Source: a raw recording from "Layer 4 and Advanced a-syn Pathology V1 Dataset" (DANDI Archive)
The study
Alpha-synuclein preformed fibrils, which seed Lewy-like aggregates, were injected into mouse primary visual cortex (V1), and neuronal calcium was imaged there in vivo: layer 4 at 3-6 months after injection, and another mouse line at an advanced stage of pathology.

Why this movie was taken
It is one of many runs collected to follow V1 activity after injection, not chosen for its content. It is a spontaneous activity run (spont02) from live Scnn1a-Cre:GCaMP8s mouse 1004 at 6 months; the file does not say whether this mouse got fibrils or was a control. Two-photon imaging shows GCaMP8s, targeted mainly to layer 4 excitatory neurons; it brightens when they fire and does not label aggregates. Left: fluorescence, fixed contrast. Right: same field, dF/F above each pixel's 30th percentile in this clip, black 0% to white +77%; fine speckle is noise, embossed edges are tissue motion. Excerpt of a 10 Hz run (raw frames 565-1164 of 3000), 4 averaged per frame, so 0.4 s per frame, 0-59.6 s. Frames were rigidly aligned (shifts up to 5 px), smoothed and downsized; bleaching is uncorrected. Fast events are blurred. Spatial scale not recorded; orientation may be rotated or mirrored.

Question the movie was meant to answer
Which cells, if any, change in calcium signal during a spontaneous activity run, when, and how are any changes distributed across the field and time?

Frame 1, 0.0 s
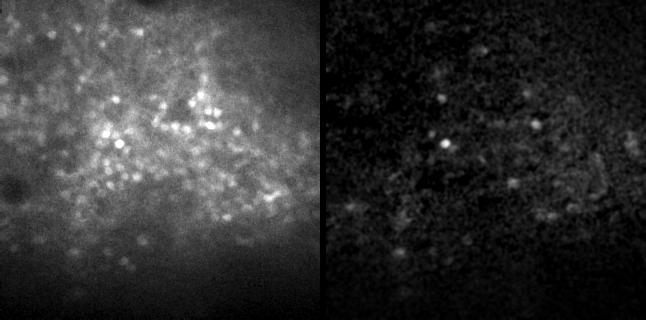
Excitatory neurons of mouse V1, mainly in layer 4, fill this field: dozens of compact somata sit in a diffuse glow of GCaMP8s-filled dendrites and axons, and the dark round gap at one edge is probably a blood vessel. In other work, these cells receive visual drive from the lateral geniculate nucleus, excite one another and upper-layer neurons, and are held in check by local inhibitory cells, which should be mostly unlabelled here. When a neuron fires, calcium enters through voltage-gated channels and binds GCaMP8s, then is pumped out, so a brightening soma reports recent spiking. This spontaneous run asks which cells the network recruits without a designed stimulus. Alpha-synuclein aggregates could alter that by disturbing synapses or excitability, but this mouse's treatment is unknown and aggregates are not labelled.

At this moment the network is sparsely active. One soma is far above its own baseline, a close neighbour and a handful of scattered cells are modestly raised, and most of the population is near rest. Many somata that are bright in raw fluorescence show little dF/F, so their brightness probably reflects indicator level or resting calcium rather than current firing. With no earlier frame, I cannot tell whether the active cells are rising or decaying.

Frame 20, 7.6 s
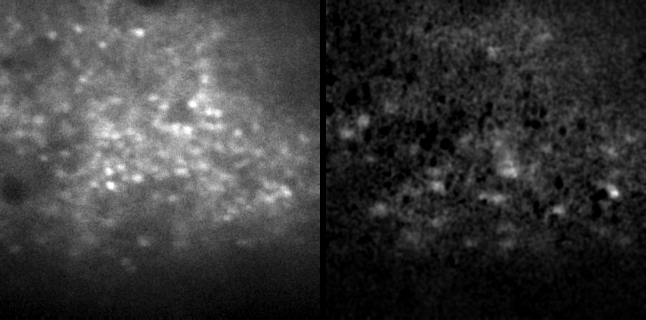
The network passes activity among small sets of neurons rather than firing as a whole. The soma that dominated the opening frame has largely lost its calcium signal by 1.2 s, as expected once firing slows and calcium is cleared. A different soma switches on sharply at 1.6 s; its immediate neighbour rises by 2.8 s and is the brighter of the two from 5.2 s. A more central neuron builds from 2.8 s to a peak near 5.6 s amid a hazy rise, probably nearby dendrites and axons or out-of-focus cells. This order could reflect shared input or local excitation, but one sequence cannot show that one cell drives another.

Diffuse signal swings up and down within 0.4-0.8 s throughout. The swings are about as large, in proportion, inside the probable vessel and in the sparsely labelled margin, so they cannot be read as neuropil input; a brightness or focus change fits at least as well. At 7.6 s somata blur and dark holes replace them in dF/F, so tissue movement makes apparent silencing unreliable. The bright soma near the edge was already rising at 7.2 s, so it has probably fired.

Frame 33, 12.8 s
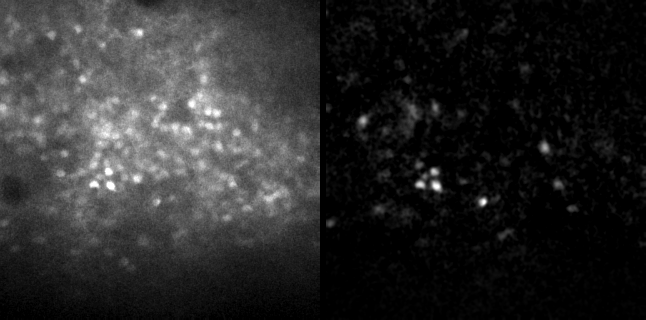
A small group of neighbouring neurons enters a sustained, overlapping active state while most of the population stays near rest. The lower cell leads at 8.4 s, the one above it is brightest at 9.2 s, and both stay strong to 12.4 s. An adjacent third cell, weak at 9.2 s, strengthens by 11.6-12.0 s. All three dim at 12.8 s, but by no more than the whole field dims, so that drop does not show that they stop firing. GCaMP8s signals from brief firing usually fade well within a second or so, so these neurons probably fired repeatedly. Shared input or mutual excitation could explain the grouping; the frames cannot separate them.

Two distant cells are also active for seconds and weaken from about 11 s, whereas another is bright at 8.0-8.8 s and largely fades by 9.6 s. A new soma below the group appears at 12.0 s and is very bright by 12.4 s, while the group is still active.

Diffuse signal drops by 9.2 s, returns at 10.0 s and again at 12.0-12.4 s, inside the probable vessel too, so brightness or focus probably contributes. Dark holes persist among sharp somata: some may be quiet cells, or cells sitting slightly out of their usual focus.

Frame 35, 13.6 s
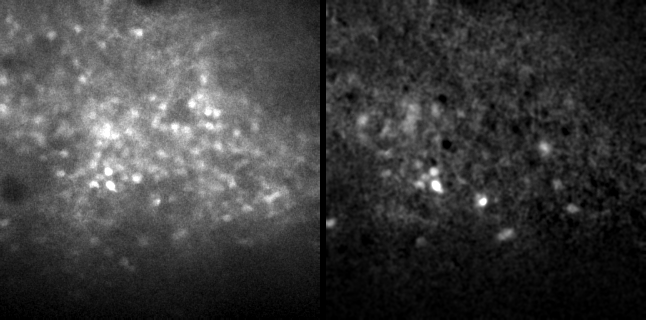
The local group keeps firing, but its members do not follow one course. Its lower cell stays at or near the display ceiling, so renewed spiking cannot be separated from a steady high level. The cell to its left fades relative to the tissue around it by 13.6 s, and the upper one rises only about as much as the background. Continued spiking probably keeps the lower cell loaded with calcium as the left one slows and clears its own. That divergence argues against one uniform input driving all three, although a shared input could still recruit them to different degrees.

The soma below the group remains strongly active, and an elongated one farther from it, faint before, brightens clearly by 13.6 s, by more than the rising background explains.

Diffuse signal climbs across much of the field, mostly at 13.6 s, while a few cell-sized spots stay dark. The probable vessel and the sparsely labelled margin brighten as well, so a brightness or focus change probably contributes and neuropil input cannot be claimed. It may also inflate the smaller somatic rises.

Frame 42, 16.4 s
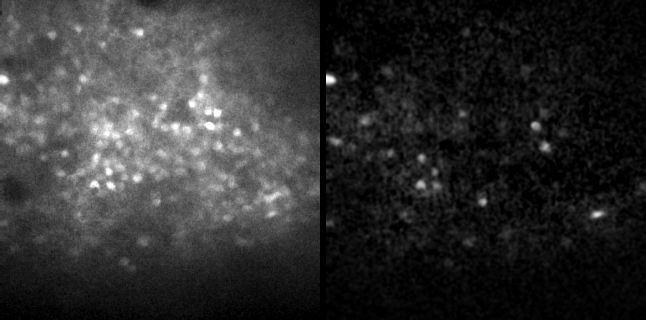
The network hands activity to new neurons as the earlier local group winds down. The group's lower cell stays strong to 14.8 s, then loses about half of its signal by 15.6 s, and the upper cell also weakens. The left cell recovers at 14.0 s and outlasts the lower one. This staggered decline suggests each cell stops firing on its own schedule. A soma just above the group rises at 16.0 s.

A neuron at the field's edge and another on the far side both appear at 15.2 s and strengthen together to 16.0 s, so common input is possible, though one coincidence could be chance. Between them, a cell that was already active in the previous seconds brightens again to a peak near 14.8 s, and its neighbour is clearly active by 16.4 s.

Diffuse signal falls sharply from 16.0 s while these somata stay bright, so it does not simply follow them. The probable vessel dims in step with the tissue, so a brightness or focus change, with the movement that blurs cells at 15.2 s, is at least as likely as ebbing neuropil input.

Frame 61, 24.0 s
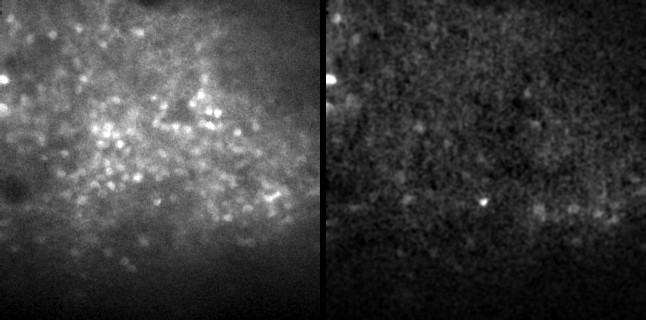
The network falls back to very sparse firing, with two neurons carrying most of the strong signal. The local group weakens by 17.6 s and is mostly near rest by 18.8 s, so its cells have probably stopped firing and cleared their calcium. The far-side and edge neurons that had risen together now separate: the far-side one fades by 17.6 s and sinks gradually toward the background by 20 s, while the edge one stays strong past 18.8 s, drops to a low at 20.0 s, then recharges by 22.0 s and stays very bright to 24.0 s, probably a second bout of firing on its own schedule. A soma below the group, already active, strengthens by 18.8 s and stays well above baseline to 24.0 s, which suggests repeated spiking.

Diffuse signal falls at 17.6 and 20.0 s and returns between and after, in the probable vessel as well as the tissue, so shared brightness or focus contributes. The soma below the group dims at both lows by more than its surroundings, so pauses in its firing probably add to that. By 24.0 s, a row of neurons on the far side rises weakly, little above the background.

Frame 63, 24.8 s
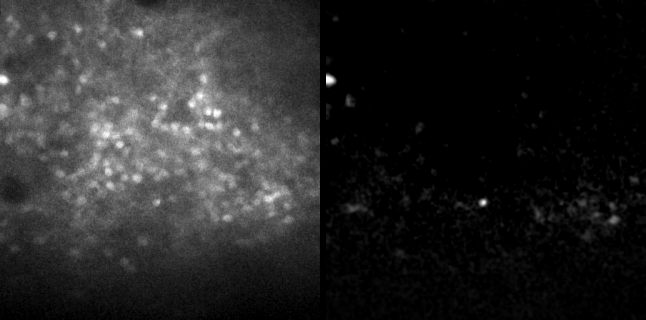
The network's two most active neurons keep their calcium high while the glow around them collapses. Diffuse GCaMP8s signal eases by 24.4 s, then drops to baseline across the upper field by 24.8 s, leaving only a faint residue lower down. The probable vessel and the sparsely labelled margin dim too, so a brightness or focus change probably contributes and a loss of synaptic drive is not shown. The upper field loses more than the lower, so the change is not perfectly uniform.

The edge neuron stays very bright and the soma below the former group dims only slightly, so continued or very recent spiking explains their signal better than the background does. A neuron beside the edge cell stands out at 24.4 s but has weakened by 24.8 s, partly because the field dims, whereas the edge cell's lower neighbour fades by 24.4 s.

The far-side row does not act as a unit: one soma near its outer end strengthens and holds above the falling background, while most of the others fade, suggesting that it alone is clearly recruited.

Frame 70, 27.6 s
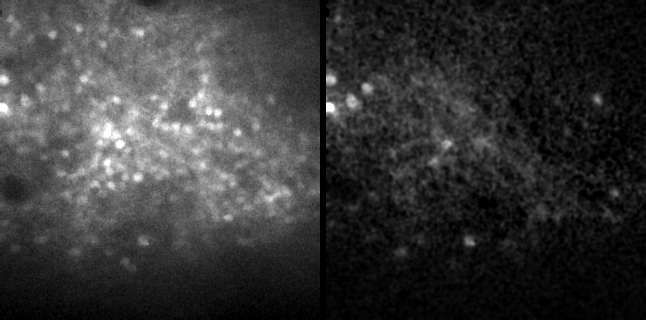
The network goes almost silent, then restarts by recruiting a local cluster at the field's edge. At 25.6 s diffuse GCaMP8s signal is nearly gone. The soma below the former group fades steadily and is lost in the background by 26.4 s, so it has probably stopped spiking and is clearing its calcium. The upper edge neuron declines more slowly and never reaches rest, so it probably still fires intermittently.

By 26.4 s diffuse signal has returned weakly, the edge cell's lower neighbour is active again, and a far-side neuron flashes, then weakens to about half by 27.2 s. At 27.6 s the lower neighbour becomes the strongest cell, and two somata beside it switch on within 0.4 s, one of them the cell seen at 24.4 s. Two central neurons and one lower in the field also rise; the upper central one is the soma that dominated the opening frame.

The glow rises field-wide, but most in a broad band from the edge cluster through the centre. That excess could be local dendrites and axons receiving input, though brightness or focus changes add to it. The edge somata stand well above it, so their rise probably reflects firing, from common drive or mutual excitation.

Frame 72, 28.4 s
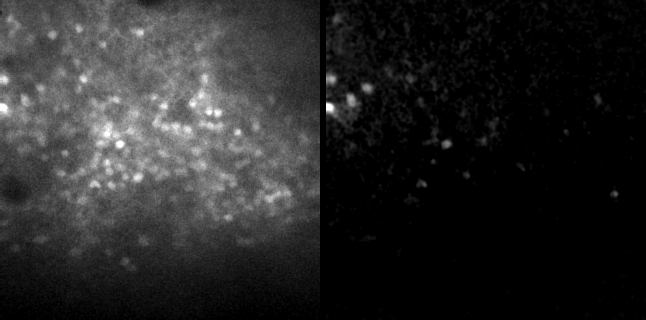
The network's restart proves mostly local: the edge cluster keeps its calcium while the glow around it collapses. Diffuse GCaMP8s signal drops first in the lower field by 28.0 s, then nearly everywhere by 28.4 s, leaving a faint residue around the cluster and above it. The loss is as large inside the probable vessel and along the sparsely labelled lower margin as among the labelled cells, so a focus or brightness shift probably accounts for much of it, and a loss of input to dendrites and axons cannot be concluded.

All four edge somata stay well above rest. The lower neighbour remains strongest, while the two recently recruited cells dim slightly by 28.4 s, no more than the field does. Of the two central neurons, the upper one holds and the lower one nearly fades. The neuron lower in the field loses most of its signal within 0.4 s, more than its surroundings do, so it probably fired only briefly.

Two small central somata now stand out weakly, one since 28.0 s. With the background falling, this may be modest activity unmasked rather than new firing.

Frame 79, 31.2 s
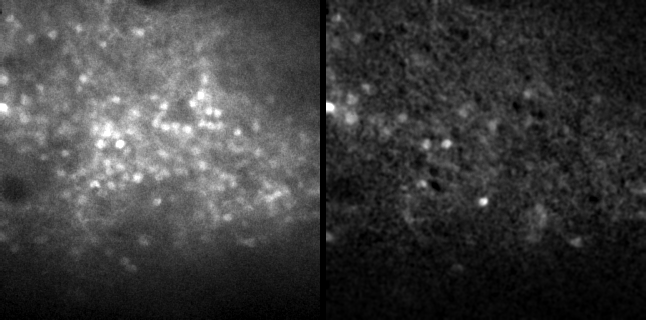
The network shifts its strong firing from the edge cluster toward the centre. The upper edge neuron weakens by 29.2-29.6 s and is almost at rest by 31.2 s, probably because it has stopped spiking. One of the two recently recruited cells weakens by 29.2 s, whereas the other dips, recovers near 30.0 s and then eases, so they do not share one schedule. Their lower neighbour stays strong throughout, so repeated firing probably keeps reloading its calcium.

The upper central neuron also holds its signal. A soma beside it appears at 29.6 s, matches it by 30.0-30.4 s and stays active, fitting common input or local excitation. At 31.2 s the soma below the former local group, silent since about 27 s, lights up again within 0.4 s, as expected from a fresh burst.

Diffuse GCaMP8s signal recovers by 29.2 s, dips at 30.4 s, then climbs field-wide, including the probable vessel. Two hazy patches also brighten, probably dendrites or out-of-focus cells. At 31.2 s embossed texture suggests tissue movement, so the weaker rises and the dark spot beside the lower central cell are not firm evidence of firing changes.

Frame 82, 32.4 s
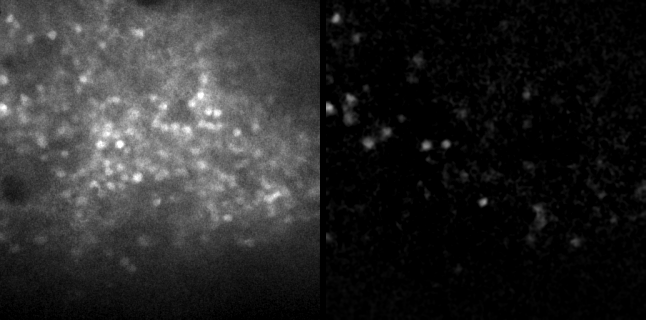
The network recruits a few more neurons locally while the glow around them vanishes. A soma between the edge cluster and the central pair strengthens from 31.6 to 32.0 s. Its neighbour, barely raised at 31.6 s, is the brighter of the two by 32.4 s although the background has collapsed, so it has very probably just fired. Of the two cells recruited beside the edge at 27.6 s, only one brightens again by 31.6 s; the second bright spot, just below it, is a different soma that is newly active, and the other original recruit stays weak.

The central pair stays active, while the soma below the former group peaks at 31.6 s and then dims but remains well above rest.

Diffuse GCaMP8s signal holds to 32.0 s, then nearly vanishes within 0.4 s across the field. The probable vessel loses as much in proportion as the tissue, so a focus or brightness shift probably explains much of it, including the edge cell's apparent dimming. One hazy patch outlasts the collapse, so it probably reflects local dendrites or out-of-focus cells.

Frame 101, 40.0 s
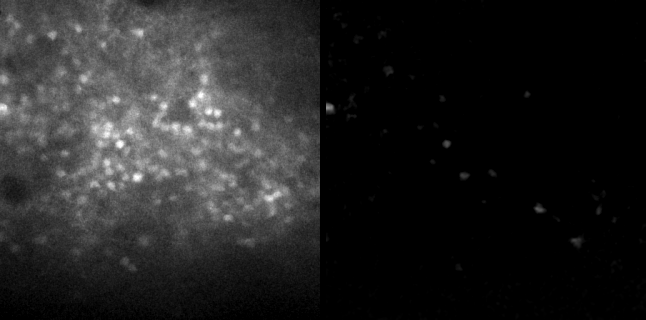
The network lets its edge and near-edge activity fade and sustains firing in a few central neurons. The two neurons that strengthened near the edge lose most of their calcium by 33.6 s. One member of the central pair also fades by 34.8 s; the other stays modestly raised, is almost at rest near 38.4 s, and stands out weakly again by 40.0 s. The soma below the former group is very bright at 32.8 s and active through 38.8 s, with a lull near 37 s: it probably fired repeatedly before nearly falling silent by 40.0 s.

A soma just above it lights up abruptly at 35.2 s, decays by 36.8 s and recovers by 38.8 s, when another nearby cell is also active. The edge cell's lower neighbour almost reaches rest by 38.0 s, then recharges by 38.8-39.2 s.

Diffuse GCaMP8s signal rises on the far side at 34.8 s and field-wide at 35.2, 37.2 and 38.8 s, and is nearly absent at 36.4 and 40.0 s. These field-wide swings also appear in the probable vessel and margin, so focus or brightness probably contributes and exaggerates somatic dimming. Two far-side somata nonetheless stand out at 40.0 s, suggesting real firing there.

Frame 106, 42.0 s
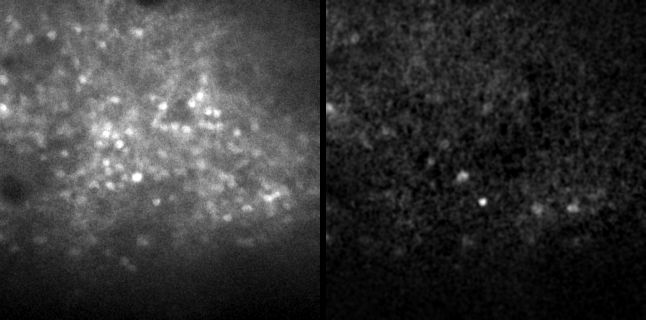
The network concentrates its strong firing in two neighbouring neurons. The soma followed since 31.2 s and almost silent at 40.0 s lights up by 40.8 s, dims at 41.2 s, then becomes the strongest cell by 41.6 s and stays high at 42.0 s. Its surroundings do not dim at 41.2 s, so two bursts of spiking explain this best. The active neuron just above it weakens at 40.4 s, then climbs to 41.6 s, while a central soma fades into the background, so nearby cells still follow different courses.

Diffuse GCaMP8s signal returns first, faintly, among far-side dendrites and axons at 40.8 s and becomes nearly field-wide by 41.6 s. The far-side start could be regional synaptic input, but the later rise is as large inside the probable vessel and in the sparsely labelled margin, so brightness or focus probably drives much of it. Of the two far-side somata, the lower fades by 40.8 s; another neuron emerges at 41.6 s and strengthens. The edge soma stays active throughout.

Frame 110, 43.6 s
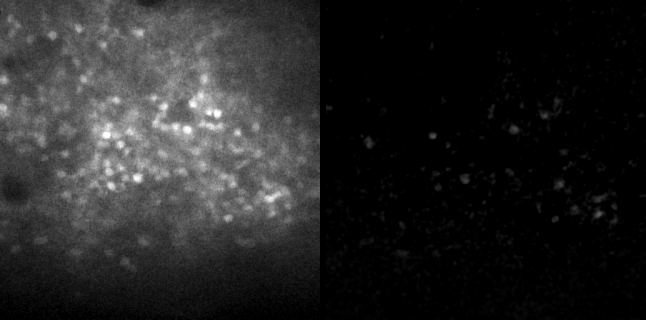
The network briefly hands activity to a few other neurons, then falls almost silent. Its strongest neuron, in the lower field, dims steadily from 42.0 s and is close to rest by 43.2 s, as expected once spiking stops and calcium is cleared. The neuron above it sinks into the background by 42.4 s but weakly re-emerges at 43.6 s. A central soma switches on at 42.8 s while the background falls, so it has probably just fired; a neuron nearer the edge, rising since 42.4 s, peaks with it. Both then fade.

Diffuse GCaMP8s signal is strongest at 42.4 s, recedes by 42.8 s and is nearly gone by 43.6 s. The probable vessel and the sparsely labelled margin rise and fall with it, so this peak cannot be read as neuropil drive; a focus or brightness shift probably contributes much of it.

A far-side cluster also brightens at 42.8 s, but streaked texture there through 43.2 s suggests tissue movement, so I would not read it as coordinated firing.

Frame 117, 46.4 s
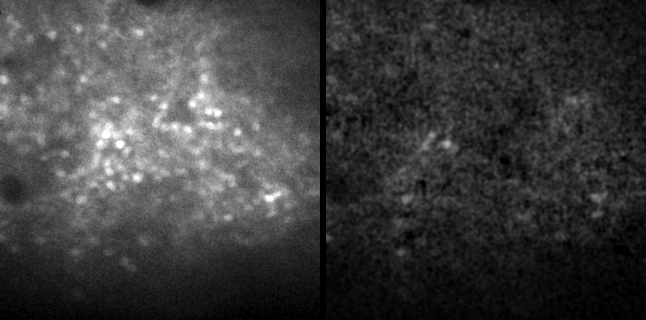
The network restarts from near silence with a small neighbourhood of neurons that hand activity between them. A soma already modestly active at 43.6 s strengthens to 44.4-44.8 s and then fades by 46.0 s, probably because it fires repeatedly and then slows. Two touching neighbours become active by 44.0 s. One fades by 45.6 s while the other, the soma that dominated the opening frame, strengthens and stays raised, so close cells again diverge. A soma above them is active only around 44.4-44.8 s, as expected from a brief burst.

In the far-side cluster, two somata stand out at 44.4 and 44.8 s, even as the background falls, then weaken. Real firing there is more convincing now than during the movement at 42.8 s.

Diffuse GCaMP8s signal rises briefly at 44.0-44.4 s, nearly vanishes by 44.8 s, then climbs field-wide at 46.4 s, in the probable vessel and margin too. Somata soften, and the first cell runs into a streak with a soma beside it next to dark holes, so movement, defocus or brightness probably contributes to that rise more clearly than neuropil input does.

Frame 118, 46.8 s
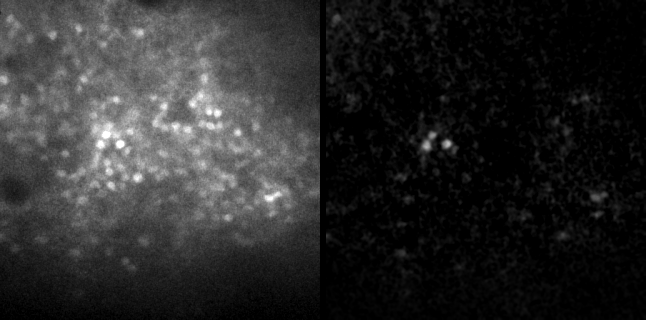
A tight trio of neighbouring neurons keeps its calcium high while the glow around it collapses. Diffuse GCaMP8s signal falls to near baseline over most of the field within 0.4 s, while the left soma of the trio brightens clearly. The right soma stays strong and the upper one holds, so all three stand far above the background. The left cell has probably just fired, and the others are still firing or have very recently fired. The left and right cells are the central pair that was active together at 30-34 s, and the right one also dominated the opening, so this is a repeated partnership. Shared input or mutual excitation could explain it.

The elongated signal at 46.4 s resolves into the left and upper somata, and the dark holes disappear. Tissue movement or defocus therefore probably smeared these cells and may exaggerate the left cell's rise. The background's loss is at least as large inside the probable vessel, so it is not evidence of lost synaptic drive.

The far-side pair remains weakly raised, consistent with modest activity there, whereas two somata below the trio fade along with the background.

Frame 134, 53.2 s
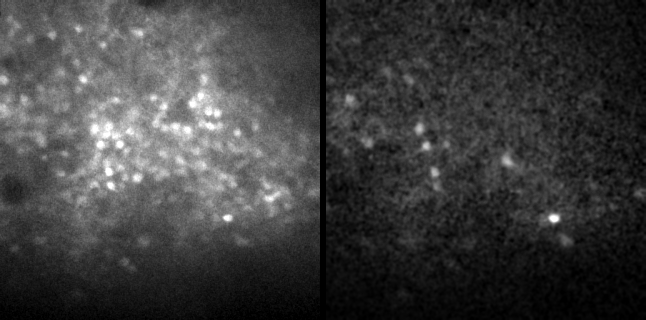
The network recruits one strongly and persistently active neuron while the trio breaks up and its neighbourhood is re-recruited cell by cell. A soma in the lower field, barely raised at 48.8 s, jumps to very high dF/F at 49.2 s, peaks near 50.0 s when diffuse GCaMP8s signal is almost absent, and stays high to 53.2 s. Its own spiking, probably repeated, explains this better than background does; the display ceiling could hide variation between bursts. A central soma appears by 49.2 s and is still active at 53.2 s.

The trio dims by 48.0 s, and its upper cell fades by 50.0 s. The left cell recharges to 52.0 s, while the right one, bright again at 49.2 s and still strong at 51.2 s, is nearly at rest by 53.2 s, so the shared episode ends on separate schedules. A soma above the left cell fires at 49.6 s and more strongly by 52.4 s. Below, the upper cell of the early local group switches on by 52.0 s and its lower partner follows weakly by 52.8 s, fitting staggered local excitation or unequal shared input.

Diffuse signal rises at 48.8, 50.8 and broadly at 53.2 s, so part of the late, weaker rises may be background.

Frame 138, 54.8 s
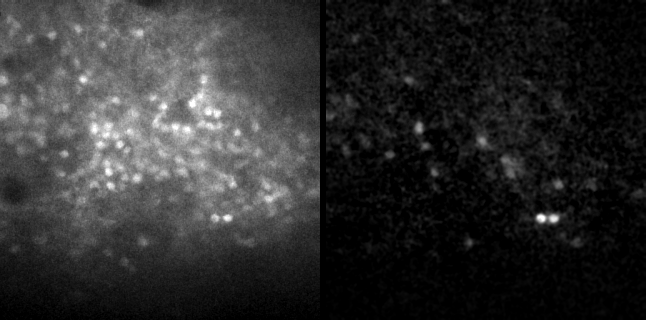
The network recruits the immediate neighbour of its most active neuron. This second lower-field soma is faint at 53.6 s, climbs through 54.0 and 54.4 s and slightly outshines its partner by 54.8 s. It also emerges as a distinct cell in raw fluorescence while the background falls, so accumulating spikes explain its rise better than movement or neuropil. The partner stays high; its slight easing is no larger than the dimming of the tissue around it, so its firing need not have slowed. Local excitation or shared input with different timing could produce this order.

In the former trio's neighbourhood, the upper soma peaks near 53.6-54.0 s and stays active, while the left cell and the one below it fade. The central soma also weakens by 54.0 s and gives way to a hazy patch beside it, probably dendrites or out-of-focus cells; another central soma switches on at 54.4 s and holds.

Diffuse GCaMP8s signal ebbs unevenly, first in the lower field by 53.6 s and more widely by 54.8 s. Regional loss of neuropil input could give this pattern, but the probable vessel and the sparsely labelled margin dim too, so focus or brightness may explain it.

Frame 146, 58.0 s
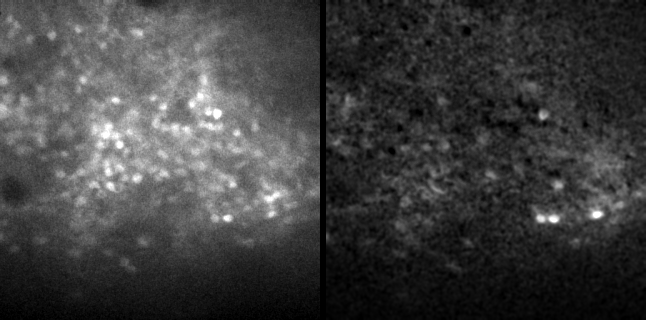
The network keeps its lower-field pair strongly active while its central activity winds down, then recruits a separate neuron on the far side. The later-recruited member of the pair leads to 57.2 s, then slows, and its partner is marginally brighter from 57.6 s. The partner's own signal barely changes relative to its surroundings, so the recruit's decline, rather than renewed firing by the partner, explains the switch. A soma just above them strengthens to 56.4-57.6 s, then eases. A central neuron switches on at 55.2 s as the hazy patch beside it fades, then weakens; the central soma recruited at 54.4 s and the upper cell near the former trio also sink into the background.

At 58.0 s the far-side soma lights up sharply within 0.4 s and stands out in raw fluorescence too, as expected from a fresh burst. A hazy rise around it probably reflects local dendrites and axons.

Diffuse GCaMP8s signal, low from 54.8 to 56.4 s, returns broadly from 56.8 s, in the probable vessel as well. Dark holes and softened somata at 58.0 s suggest movement, so another soma that brightens higher in the field, beside a dark band, is less certain evidence of firing.

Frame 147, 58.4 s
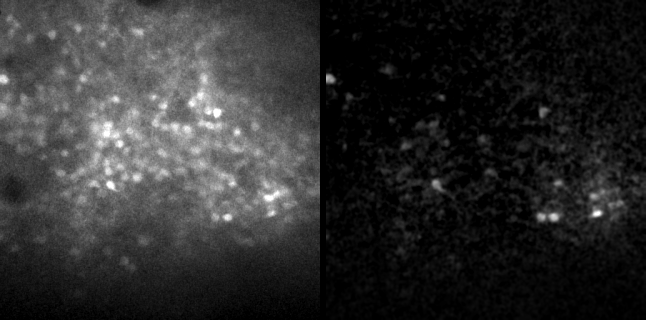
Far-side recruitment spreads and two distant neurons switch on while the glow over the rest of the field collapses. Diffuse GCaMP8s signal drops to near baseline over most of the field within 0.4 s and lingers mainly around the far-side soma, which stays bright. The probable vessel dims as much, so brightness, movement or focus probably accounts for much of the drop. A second soma just above the far-side one rises clearly, with weaker signals beside it. Local excitation or shared regional input could recruit these neighbours, while the lingering haze is probably their dendrites and axons.

At the opposite edge, above the probable vessel, a soma brightens sharply in both raw fluorescence and dF/F despite the falling background, as expected from a fresh burst; it is the upper edge neuron that was active at 15-25 s. A central neuron also stands out with a short tail. It is the lower cell of the early local group, which showed the same tail then, so the tail is probably a proximal dendrite rather than residual displacement from the motion edge at 58.0 s.

The lower-field pair eases slightly, about as the field does. The doubtful soma higher up persists as the dark holes clear, making real firing there more plausible.

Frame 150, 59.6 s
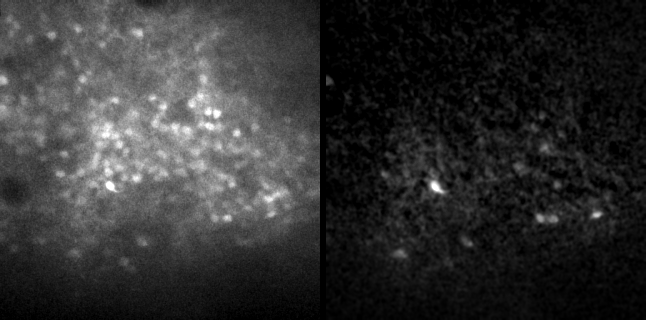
The network falls almost silent, then one central neuron fires strongly as the background begins to return. Diffuse GCaMP8s signal is nearly absent over the upper field by 59.2 s. The soma above the probable vessel loses calcium gradually, to about half by 59.6 s relative to the dimming tissue, as expected once a burst ends, and the soma higher up remains visible to 59.2 s but is lost in the background by 59.6 s. The far-side neighbours also fade, leaving their brightest cell active but weaker.

The central neuron, the lower cell of the early local group, stays modestly raised through the lull, then brightens sharply within the last 0.4 s, far more than the tissue around it, so a fresh burst is likely. Its tail persists throughout and brightens with it, as a proximal dendrite would.

Two somata in the sparsely labelled lower margin also emerge, though that margin brightens as a whole, so a focus or brightness shift could contribute. The lower-field pair dims, its right cell more, so even these partners wind down unequally.

